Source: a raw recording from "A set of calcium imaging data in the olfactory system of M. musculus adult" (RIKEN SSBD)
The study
In vivo two-photon GCaMP imaging of the adult mouse olfactory system (sensory neuron cell bodies, their axon terminals in glomeruli, and mitral/tufted cells), comparing activity during nasal airflow and during odors at several dilutions.

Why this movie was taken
It is one recording of many, apparently field of view 3 of a valeraldehyde series (read from the file name), and was not chosen for what it shows. The mouse is tracheotomized, with artificial sniffing at one cycle per 0.6 s (inferred). GCaMP3 (brighter when calcium rises) is in mitral/tufted cells, probably dendrites in glomeruli (inferred). Odor: valeraldehyde 1:100 (from the file label) for 12 s; onset about 55 s is inferred from signal timing in sampled trials, not recorded, so latency cannot be measured. Both panels show the same 294 x 24 µm strip, 0.66 µm per pixel. Top: fluorescence, lightly smoothed. Bottom: dF/F against the 48-53 s mean, 4 µm blur: black no change, red +30%, yellow +80%, white +150% or more, blue -25%, cyan -50%. 304 frames, 0.092 s apart, each the mean of 3 scans, 48.0-75.9 s of an 81 s recording. No motion or bleaching correction; no sniff trace.

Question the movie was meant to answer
Does calcium signal in this strip change around odor exposure, and if so where, when and in which direction?

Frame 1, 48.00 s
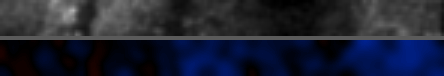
Mitral and tufted cells, the output neurons of the olfactory bulb, are being filmed here, probably through their dendritic tufts in glomeruli. Each glomerulus normally collects axons from sensory neurons sharing one receptor type. Those axons release glutamate onto the tufts, while periglomerular and short-axon cells supply inhibition, so an odor can either raise or lower a tuft's calcium. Sensory neurons are also known to respond to airflow itself, so artificial sniffing every 0.6 s may already drive the circuit before valeraldehyde arrives. The experiment asks how odor input adds to, or suppresses, that ongoing activity.

GCaMP3 labels patches of neuropil at both ends of the strip, consistent with two or more glomeruli, with a weakly labelled stretch between them; the narrow dark gap beside the brightest patch could be a vessel or a glomerular border. The tissue is in its pre-odor state, but not uniform: GCaMP3 sits modestly below its 48–53 s mean in the right-hand neuropil and parts of the middle, while the left-hand patches stay close to theirs. The right-hand tufts may be in a low-calcium phase between airflow-driven rises. One frame cannot separate that from slow drift or slight tissue movement, and the dim middle is especially sensitive to noise.

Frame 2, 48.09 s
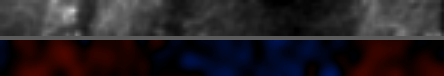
The mitral/tufted neuropil at both ends of the strip brightens together within one 92 ms step, while the dim middle stays mostly below its pre-odor mean. The right-hand tufts go from clearly below their mean to at or slightly above it, and the left-hand patches from near their mean to modestly above. Slow drift is now an unlikely explanation for the right-hand low, because it reversed too quickly.

A near-simultaneous rise in separate glomeruli would fit a shared input, such as airflow-driven sensory neurons exciting many tufts at once; GCaMP3 can begin to rise this fast, though it decays more slowly. The step is small, and the tissue could equally have shifted slightly in depth with breathing or pulse, which would also change both ends together. Recurrence every 0.6 s would favor a sniff-locked origin without excluding sniff-locked movement. The inferred odor onset is still about 7 s away, so this is probably baseline fluctuation, not a valeraldehyde response.

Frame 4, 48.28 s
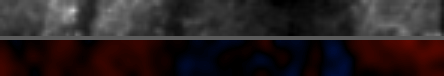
The tufts at both ends of the strip complete a small, shared calcium-like rise and begin to come down, while valeraldehyde is still probably absent. GCaMP3 climbs further to a peak near 48.18 s, roughly 8–11% above the pre-odor mean, then eases by 48.28 s. The brightest patch gives back most, falling to about 4%, whereas the patch across the dark gap and the right-hand tufts keep about 60–65% of their peak. The middle stays patchy around its mean, with no consistent response.

A rise over about 0.2 s fits one airflow-driven volley from sensory neurons reaching several glomeruli. The fall could be calcium clearing: in beating heart cells GCaMP3 signals decayed in about 0.22–0.25 s [PMC4630588], so a loss of a few percent within 92 ms is fast but not out of reach. Noise or slight movement in depth may still contribute. The neuropil landmarks stay in place, which argues against a large sideways shift. Less than one sniff cycle has been seen, so rhythmicity remains untested.

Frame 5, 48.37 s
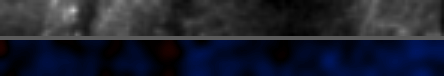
The tufts at both ends of the strip lose their small gain, and GCaMP3 now sits slightly below its pre-odor mean, by about 2–6%, across most of the tissue, the weakly labelled middle included. The right-hand neuropil falls furthest, by about 12 percentage points in 92 ms. The left-hand patches lose about 7–8 and the middle only about 3–4.

This graded fall fits calcium leaving tufts that had just been driven to different degrees, the right-hand ones most. It is fast for GCaMP3, but a partial fall within one step is possible if calcium entry stops abruptly. A slight change in tissue depth, from pulse or breathing, could also lower every region together, and one fall cannot separate the two. The main landmarks hold their sideways position.

The earlier reading of the rise as an airflow-driven volley therefore stays possible but unproven, since movement could have produced both phases. Later odor responses should be judged by whether they outlast and exceed these swings.

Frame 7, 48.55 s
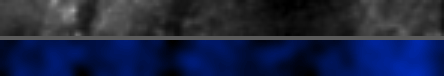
The mitral/tufted tufts stay in a shared low phase, which deepens most in the right-hand neuropil. GCaMP3 there drops mainly by 48.46 s and only slightly further by 48.55 s, reaching about 14% below its pre-odor mean. The left-hand patches settle at roughly 9% below and the dim middle at about 6%.

A fall that slows over successive steps could be calcium clearing from the right-hand tufts between airflow-driven inputs, perhaps added to a dip common to the whole strip. Movement in depth remains an alternative, because every region is low together and the fine processes dim in place, which lower calcium within them would also produce.

The right-hand tufts were also low at 48.00 s, so their return to a trough roughly fits the 0.6 s sniff cycle. One cycle cannot establish rhythm; a new shared rise soon would strengthen it.

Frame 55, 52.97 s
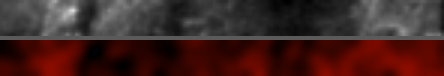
The mitral/tufted neuropil is now clearly cycling around its pre-odor level, with no sustained shift. Between 48.55 and 52.97 s its calcium signal rises and falls about once every 0.60 s, in step with the presumed artificial sniff, so the rhythm I was waiting for is well supported and probably comes from airflow-driven sensory input. The swings are largest in the right-hand neuropil, about 25% from trough to peak, and smaller in the left-hand patches and the middle.

In the latest cycle the brightest patch and the right-hand neuropil fall from about 12–15% above the mean at 52.42 s to roughly 8–12% below it at 52.70 s, then climb back to about 14% above by 52.97 s. The patch across the dark gap runs about one 92 ms step behind: it is still near +10% at 52.51 s and reaches its low at 52.79 s, while the brightest patch is already recovering.

Glomeruli are known to differ in sniff phase, and the different amplitudes and lag weaken the case for one uniform movement in depth. Sniff-locked tilting of the tissue could still mimic them. Odor responses should be judged against whole-cycle averages.

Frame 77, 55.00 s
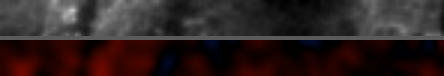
The mitral/tufted tufts complete another sniff-length cycle around their pre-odor level, with no sustained odor response yet. GCaMP3 reaches a trough at 54.45–54.54 s, about 13% below the mean in the right-hand neuropil and 7–8% below in the left-hand patches. This comes about 1.8 s, or three 0.6 s sniffs, after the 52.70 s trough, which strengthens the case for a sniff-locked rhythm.

The recovery is staggered. The brightest patch is already above its mean at 54.63 s and peaks at 54.72 s, while the patch across the dark gap and the right-hand neuropil are then still low and both peak about 0.1 s later, at roughly 7% and 14%. Different receptor types may differ in their airflow drive, or local inhibition may delay some tufts. The shared trough could still include movement in depth.

At 55.00 s the two left-hand patches turn upward again, to about 6–8%, when the sniff rhythm alone should be carrying them down, and while the right-hand neuropil keeps falling to near its mean. This may be the first trace of valeraldehyde input, but the step is small and one frame cannot distinguish it from cycle-to-cycle variation.

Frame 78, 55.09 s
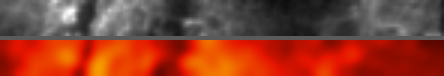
The mitral/tufted tufts abruptly leave their sniff-sized fluctuation, probably because valeraldehyde-driven sensory neurons have begun releasing glutamate onto them. Within 92 ms GCaMP3 climbs to roughly 40–45% above the pre-odor mean in the two left-hand patches and in the middle around the dark profile, about three times the earlier upswings. That part of the middle jumps most, having been near its mean at 55.00 s, while the right-hand neuropil gains only about 17 points, to a level close to its usual sniff peak.

The gap between the left-hand patches and the dark stretch beside the middle rise less, to about 20–30%, and the landmarks hold their positions. This argues against a uniform brightening or a large sideways shift; a sudden move in depth still needs excluding, by seeing whether the rise lasts beyond one sniff. Because odor onset was inferred from such signals, the timing is not independent proof.

I treated the middle as a mere gap between glomeruli; it probably contains responsive dendrites with low resting fluorescence.

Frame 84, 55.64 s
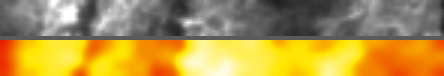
The mitral/tufted tufts hold a strong, graded excitation through a full sniff cycle, so a brief jerk in depth no longer explains the rise. GCaMP3 in the brightest patch reaches about 87% above its pre-odor mean by 55.27 s, then levels off at 92–96%. The middle dendrites climb to roughly 80–125% by 55.46 s and stay there, highest around a fixed, dark cell-sized profile. Their low resting fluorescence inflates that percentage, but the processes there also brighten outright. The right-hand neuropil rises more slowly, to about 55%, so it too responds beyond its sniff range.

The patch across the dark gap behaves differently: it peaks near 63% at 55.18 s, sags slightly to about 55% by 55.37 s while its neighbours are still climbing, then rises to a higher peak of about 73% at 55.64 s. The two peaks are less than one sniff apart, so airflow gating is plausible but not established; an early burst of input followed by brief local inhibition, then the next airflow pulse, would also fit. Elsewhere, sustained glutamate release and slow GCaMP3 decay probably smooth the cycle into a plateau.

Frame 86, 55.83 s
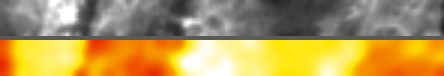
The tuft across the dark gap starts another fall while its neighbours gain, so valeraldehyde has not driven all these glomeruli into the same plateau. GCaMP3 in that patch drops from about 73% above its pre-odor mean to roughly 54% over two steps. Meanwhile the brightest patch climbs from about 92% to 107%, the middle dendrites around the dark profile rise from about 120% to 137%, and the right-hand neuropil gains slightly, to about 60%.

The oblique process within the falling patch dims without moving, and tissue on both sides rises, so a shared depth shift cannot explain the drop, although local tilt could contribute. Losing about a quarter of the added signal in 0.18 s is plausible for GCaMP3 if calcium entry is cut sharply. Glutamate release onto this tuft probably pauses between airflow pulses, earlier in the cycle than its neighbours', perhaps sharpened by periglomerular inhibition. A trough near 56.0 s, one sniff after the last, would support that.

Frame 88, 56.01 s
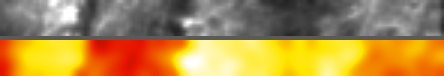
The tuft across the dark gap sinks into a deeper trough about one sniff after its last, so airflow timing may still gate its valeraldehyde input. GCaMP3 there steps down evenly, from roughly 54% above the pre-odor mean to 43% and then 34%, well below the 55% low at 55.37–55.46 s. Its oblique process dims in place. Losing over half the added signal since about 55.64 s is compatible with GCaMP3 decay once calcium entry nearly stops.

The deeper low suggests that excitation is weakening between sniffs, either because the sensory axons release less glutamate or because periglomerular inhibition is growing; two cycles cannot separate these. The bottom may not have been reached.

The brightest patch also begins to turn down, from about 107% to 90%, and the middle dendrites around the dark profile slip from about 137% to 126%, while the right-hand neuropil holds near 58%. These falls may be the downstroke of the sniff, arriving later here than across the gap, but a minor depth change could contribute.

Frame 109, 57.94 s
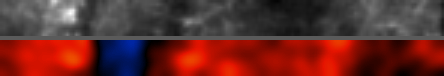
Valeraldehyde excitation has become weaker and has split by glomerulus, although the odor is probably still on: most tufts remain excited, but the patch across the dark gap has gone from excitation to slightly below rest. GCaMP3 in the core of that patch crosses its pre-odor mean near 57.3 s and stays roughly 3–9% below it through a whole sniff, deepest at the end, with little rhythm left; its oblique process is barely distinguishable. This is no longer just a trough between sniffs. Because neighbours stay raised, a uniform depth shift or bleaching cannot explain it, although local tilt could add to it.

The tuft may be losing its airflow-driven glutamate, through sensory adaptation or presynaptic inhibition, or be held down by periglomerular or short-axon cells. In other mouse bulbs, suppressed mitral/tufted calcium was nearly always accompanied by suppressed glutamate input [PMC8059884], which favors loss of drive; calcium alone cannot decide.

Elsewhere the plateau has given way to a sniff-length wave. The brightest patch rises from about 30% to 61% near 57.67 s and returns, and the middle dendrites around the dark profile from about 35% to 58%. The right-hand neuropil peaks one step later, at only about 27%. Weaker overall drive probably exposes this rhythm.

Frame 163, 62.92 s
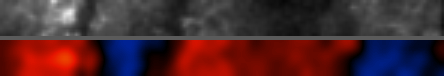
About two-thirds through the inferred odor period, the mitral/tufted response has declined further, and a second glomerular territory has lost its net excitation. The right-hand neuropil, still raised on average around 57.9 s, now swings only from about 3% above its pre-odor mean to 13% below it. Its troughs match those before valeraldehyde, but its upswings are blunted, so each airflow-driven input is probably weakened by sensory adaptation or by inhibition from periglomerular and short-axon cells.

The patch across the dark gap stays about 10–14% below its mean throughout the sniff. Its sniff swing is only about 5%, against about 15% before odor, while the brightest patch beside it swings by about 30%. A loss of rhythm this local is hard to explain by sniff-locked movement. Suppression lasting some 5 s makes a brief undershoot unlikely.

The brightest patch remains excited, cycling between roughly 11% and 40%, and the middle dendrites around the dark profile between about 7% and 28%. Their persistence argues against global adaptation or uniform bleaching, but slow local drift could still deepen the lows. Recovery toward baseline after odor offset would support odor-linked suppression.

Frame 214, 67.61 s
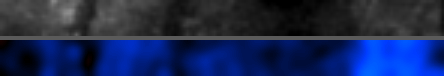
Valeraldehyde-linked excitation ends abruptly rather than fading away. From 62.92 to 66.69 s the brightest patch and the middle dendrites keep pulsing once per presumed sniff, to about 33–42% and 26–32% above the pre-odor mean. After the 66.69 s pulse GCaMP3 falls close to the mean within about 0.4 s, and where the next pulse is due, near 67.2 s, it barely rises. Both then slip about 10% below the mean by 67.61 s. This comes about 12 s after the onset signal, so withdrawal of odor drive explains the loss better than gradual adaptation; the end of the stimulus was not recorded.

Suppression outlasts the excitation. The patch across the dark gap stays about 10–17% down with almost no rhythm, while the right-hand neuropil regains only a little near 67.24 s before sinking to roughly 25% below, deeper than any pre-odor trough. The final shared dip falls where a sniff trough is expected, perhaps with movement in depth. Strong regional differences oppose uniform bleaching alone, but slow bleaching or focal drift could exaggerate the lows. Recovery after offset remains the key test.

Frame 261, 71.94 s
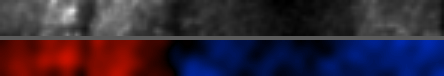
Mitral/tufted tufts have recovered from the late-odor suppression, and the two left-hand glomerular patches have overshot, about 4–5 s after the inferred odor offset. The recovery is built up sniff by sniff and at different rates. GCaMP3 pulses in the brightest patch return first, peaking near 19% at 67.89 s and 41% by 69.09 s. The patch across the dark gap lags, with successive peaks from about −6% at 67.89 s through 10% at 69.09 s to 41–44% at 70.9–71.5 s; its sniff rhythm, nearly absent during odor, is now larger than before odor. The right-hand neuropil regains its upswing by 68.5 s and moves between about +12% and −14%, close to its pre-odor range. This supports a reversible, probably odor-linked suppression and argues against bleaching as its main cause.

The overshoot is probably an off-response: sensory terminals recover or presynaptic inhibition lifts, so each airflow pulse releases more glutamate. Lingering valeraldehyde is possible, but the middle dendrites, the strongest responders at onset, stay about 5–10% below their mean. The two left-hand patches now rise and fall nearly together, so the earlier lag was not a fixed property of that glomerulus. Local focal drift remains possible.

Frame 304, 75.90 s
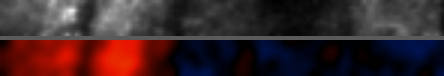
Four seconds on, and about 9 s after the inferred odor offset, the two left-hand glomerular patches still have not returned to their pre-odor state. The patch across the dark gap grew until about 73.3 s, when its sniff peaks reached about 59% above its mean and exceeded those of the brightest patch, and has eased only slightly since. In the last sniff its GCaMP3 swings from roughly 12% to 48%, and the brightest patch from about 5% to 40%. Both rise steeply together from 75.53 s and peak at 75.72 s, but the patch across the gap remains higher as they fall.

The middle dendrites are back near their mean, and the right-hand neuropil cycles between about −16% and +7%, so the persistent gain is local. It is carried largely by enlarged sniff swings: about 35% peak to trough across the gap, against about 15% before odor. Stronger airflow-driven release or weakened inhibition could produce this, but its duration leaves slow focal drift possible.

Overall, calcium does change around the inferred valeraldehyde period: widespread excitation at onset, region-specific suppression, then a left-hand rebound that is probably, not certainly, odor-linked.

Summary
Mitral/tufted dendrites receive glutamate from sensory axons and inhibition from local interneurons, so their calcium reports the balance of the two. Before odor, calcium in several tufts rose and fell every 0.60 s, by about 15–25% from trough to peak, probably driven by airflow. At about 55.09 s excitation began across the strip. By 55.6–55.8 s it peaked at roughly 107% in the brightest patch, 137% in the middle dendrites around the dark profile, 74% in the patch across the dark gap and 60% in the neuropil at the opposite end. It then weakened, and the regions diverged. The patch across the gap fell below rest from about 57.3 s and nearly lost its sniff rhythm; the opposite-end neuropil lost its net excitation by about 60–62 s.

The brightest patch and middle dendrites kept pulsing once per presumed sniff until 66.7 s, then collapsed within about 0.4 s, so withdrawal of odor drive explains the end better than adaptation. Pulses then returned sniff by sniff, first in the brightest patch and 1–2 s later across the gap, where they grew larger than before odor and stayed so to 75.90 s. The middle dendrites did not overshoot.

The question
Calcium does change, and the movie shows where and in which direction fairly clearly, but when only partly. Excitation is widespread at 55.09–55.8 s. From 57.5 to 67.6 s the patch across the gap stays about 5–15% low while its neighbours are raised; the opposite-end neuropil averages about 3–7% low from 60 to 66.6 s. Middle-dendrite excitation lasts about 12 s, matching the stated exposure. Onset was inferred from similar signals, so latency and causation remain unproven.

Three other valeraldehyde trials of nearly the same strip show which parts repeat: the broad onset, early decline and nearly flat late-odor trace across the gap, pulsing excitation in the brightest patch and middle, and its end near 67 s. Net suppression repeats poorly. Across the gap the late-odor level was about −6%, +1% and +3% in those trials, and the opposite-end neuropil stayed excited. Sideways drift was only about half a micrometre, but the trials are not in an identical plane, and none is a blank, so focal drift is not excluded.

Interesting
First, one tuft is excited, then within 2–3 s loses most of its excitation and sniff rhythm beside a tuft that stays excited. The loss of response repeats; the fall below rest is less secure. In other mouse bulbs, suppressed mitral/tufted calcium was nearly always accompanied by suppressed glutamate input [PMC8059884], yet it persisted when GABA-B presynaptic inhibition was blocked [PMC8578712]. Reduced sensory firing is therefore a strong candidate, with postsynaptic inhibition still possible. Imaging glutamate and calcium in the same tufts would test this.

Second, the middle dendrites drop from their early peak within 2–3 s, then pulse with each presumed sniff at a fairly steady level until about 66.7 s. Fast adaptation or inhibition may set a stable gain that preserves sniff timing. The pattern appears in all four trials, though its airflow locking is inferred; recording airflow and changing sniff rate or odor dilution would test it.

Third, after odor the brightest patch rebounds in every trial, while the patch across the gap grows late in this trial and two of the other three, starting from about 68 s to 73 s. The middle never rebounds clearly. Repetition makes pure chance drift less likely, but the variable timing leaves the cause open: recovery of sensory terminals, disinhibition or lingering odor. Blank trials with a calcium-insensitive marker would test it.

